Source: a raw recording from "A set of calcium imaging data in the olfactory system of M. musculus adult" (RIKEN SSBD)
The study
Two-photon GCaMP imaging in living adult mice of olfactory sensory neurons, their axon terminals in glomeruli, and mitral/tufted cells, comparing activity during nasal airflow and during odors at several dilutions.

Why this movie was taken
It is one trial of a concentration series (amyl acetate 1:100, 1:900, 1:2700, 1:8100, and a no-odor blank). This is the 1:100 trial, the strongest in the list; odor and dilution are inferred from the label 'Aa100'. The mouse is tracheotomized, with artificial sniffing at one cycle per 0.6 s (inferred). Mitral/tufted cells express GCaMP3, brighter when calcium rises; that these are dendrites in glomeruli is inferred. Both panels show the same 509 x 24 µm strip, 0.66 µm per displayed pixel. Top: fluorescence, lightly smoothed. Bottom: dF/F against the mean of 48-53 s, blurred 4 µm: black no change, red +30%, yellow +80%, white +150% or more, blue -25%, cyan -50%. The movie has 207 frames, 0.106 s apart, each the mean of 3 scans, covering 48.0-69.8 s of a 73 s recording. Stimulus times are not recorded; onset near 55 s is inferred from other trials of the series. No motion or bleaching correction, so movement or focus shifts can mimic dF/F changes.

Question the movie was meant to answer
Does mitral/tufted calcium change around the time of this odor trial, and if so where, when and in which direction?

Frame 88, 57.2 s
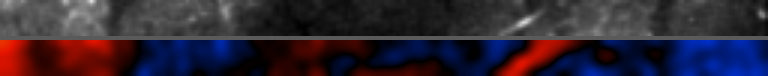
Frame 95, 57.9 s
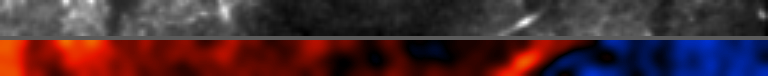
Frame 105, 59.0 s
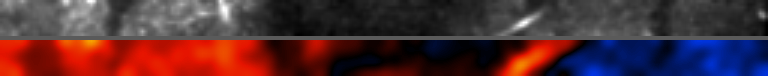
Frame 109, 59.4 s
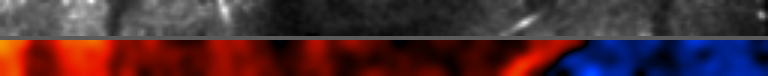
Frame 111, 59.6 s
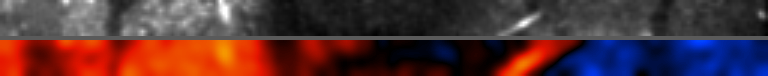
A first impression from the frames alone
Odor moves one glomerulus's pulses by nearly half a sniff cycle. Seen, as measured in the notes: before odor the patch crests about 0.1 s after the dim middle region; during odor it pulses strongly (for example high at 59.1 s, low at 59.4 s, high at 59.6 s) about 0.4 s after it. The middle region's own timing barely changes. The notes report the same shift at every dilution and not in the blank. Inference: airflow-driven and odor-driven input may reach the same tufts at different sniff phases, or inhibition may delay each burst. A phase that changes with odor but not with dilution could carry odor identity. Frames 0.106 s apart, each averaging three scans, limit timing precision.

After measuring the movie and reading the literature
Odor flips one glomerulus's sniff-locked pulse timing
In one patch of a mouse's olfactory bulb, calcium pulses that follow each artificial sniff change their timing by nearly half a sniff cycle while odor is present, in all four odor trials over an 81-fold range of labelled dilution and not in the one blank trial.

Cause is untested here: there is no airflow trace, no sensory-axon recording, no second odor and no manipulation of inhibition.

What is seen is a timing change. Before odor, most of this strip of mouse olfactory bulb pulses once per artificial sniff, about every 0.6 s. During odor, one tuft's pulse moves by 0.249-0.274 s in 4 of 4 odor trials and by -0.006 s in the 1 blank. That is 0.42-0.46 of a cycle; 'later by 0.27 s' and 'earlier by 0.33 s' cannot be told apart. The bright process moves with the tuft, and the dim middle by 0.041 s or less. Of 9 regions measured, only this tuft shows the shift consistently.

Processing does not explain it. The shift survives detrending choices and a synthetic slow rise, odd and even frames, further averaging, both halves of the strip, and 11 of 11 column blocks. Motion is too small. The movie averages three scans per frame; this blurs pulses equally before and during odor.

Mechanism is inferred. Smooth slides lasting 1-2 s fit the transition worse than an old pulse fading while a separate one grows, in 4 of 4 trials. The two-pulse model is more flexible, and a slide with free amplitude was not tested. At 1:100 the tuft is nearly pulseless for about 1.6 s. At 1:8100 a gap is suggestive; at 1:900 and 1:2700 it cannot be separated from an abrupt jump, because analysis windows across an antiphase jump also show a dip. Pulses nearly vanish in two other tufts, but the middle and left regions keep much of theirs and the left edge gains 3.3-4.8 times, so odor does not silence the whole field. Sniff-locked inhibition cutting a tonic response remains possible; the nearly symmetric pulse shape does not decide.

The idea that phase carries odor identity is not tested by one odor. Stability over dilution is good but not exact: 1:2700 differs by about 0.02 s, and lag against brighter neighboring tissue varies by 0.065 s. Similar plateaus at the three weaker dilutions suggest saturation may contribute.

The nearest paper that I opened, PMC7378796, describes odor-evoked phase shifts in putative mitral cells. The likely source, Iwata, Kiyonari and Imai 2017, could not be opened. A citing paper says that it shows glomerulus-specific, sniff-driven oscillation to be crucial for phase coding of odor identity, and the file label points to its Figure 6 or S6. The observation is real, and most likely the source study's own point.

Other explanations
1. Tonic odor excitation cut by sniff-locked inhibition, giving near-inverted pulses (about 20%). For: 0.42-0.46 cycle is near inversion. Against: not exactly half a cycle. Undecided: G's pulse shape is nearly symmetric (rise 0.27-0.31 s, fall 0.29-0.33 s).
2. The same burst progressively delayed or advanced by inhibition (about 10%). Against: 1-2 s slides, and a 1 s advance, fit worse in 4 of 4 trials. For: at 1:2700 phase drifts from about +0.20 to +0.25 s in the first cycles, and a slide with independent amplitude was not tested.
3. Changed airflow timing when the valve switches (about 2%). Against: the middle moves 0.041 s or less in the same frames, and the blank does not shift G although its middle and left patches show their own transient near 55 s. A difference between odor and blank valves cannot be excluded.
4. Motion, focus, averaging or detrending (under 1%). Against: checks.
5. Out-of-focus bleed (about 2%). Against: 11 of 11 column blocks agree, with sharp borders.

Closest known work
- Nearest that I opened: PMC7378796 (passages). Same: respiration-locked output neurons, with a section on odor-evoked phase shift in putative mitral cells. Differs: described as phase advance in patch recordings, and no dilution series in the passages I read. Left as new against it: one tuft's near-antiphase shift, repeated over four labelled dilutions in population calcium.
- Iwata et al. 2017 (no PMC id found, not opened): by title and citing text the same concept and probably these data, so what is left as new against it may be nothing.
- PMC12506969 (passages opened): summarizes Iwata; own work is airflow discrimination.
- PMC12236928 (passages opened): early-activated glomeruli and mitral/tufted cells carry identity across concentration; not a shift from airflow pulses.
- PMC3027679 (passages opened): airflow alone synchronizes air-sensitive mitral/tufted units in rat; not glomerular imaging.
- PMC8059884 (passages opened): glomerulus- and odorant-specific input latencies.
- PMC6325545 (passages opened), PMC10957668 (passages opened), PMC9354957 (passages opened): more distant.
- PMC6597857 and PMC3610170: opened, no search-word match; abstracts only used.

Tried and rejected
- My earlier wording that odor silences pulses 'across the field' is withdrawn: of 8 other regions only R1 and R2 fall below 0.2.
- My earlier reading of the amplitude dip as proof of silence in all trials is withdrawn: a gapless antiphase jump also dips in these windows.
- My earlier 'third phase' at the left edge is withdrawn as too close to the middle's phase.
- Averaging: the movie's three-scan frames damp pulses but add no phase difference between windows; averaging pairs of frames again changes the shift by 0.001 s or less. Raw single scans were not available.
- Slow-rise artefact: rejected. Motion: rejected for G, although the 1:900 pre window has transient movement (sd about 1 px whole strip, 0.35 px in the G window).
- Clock drift: rejected.
- Pulse asymmetry as a test of inhibition: inconclusive.
- A persisting airflow vector moves the odor crest by only 0.010-0.020 s.

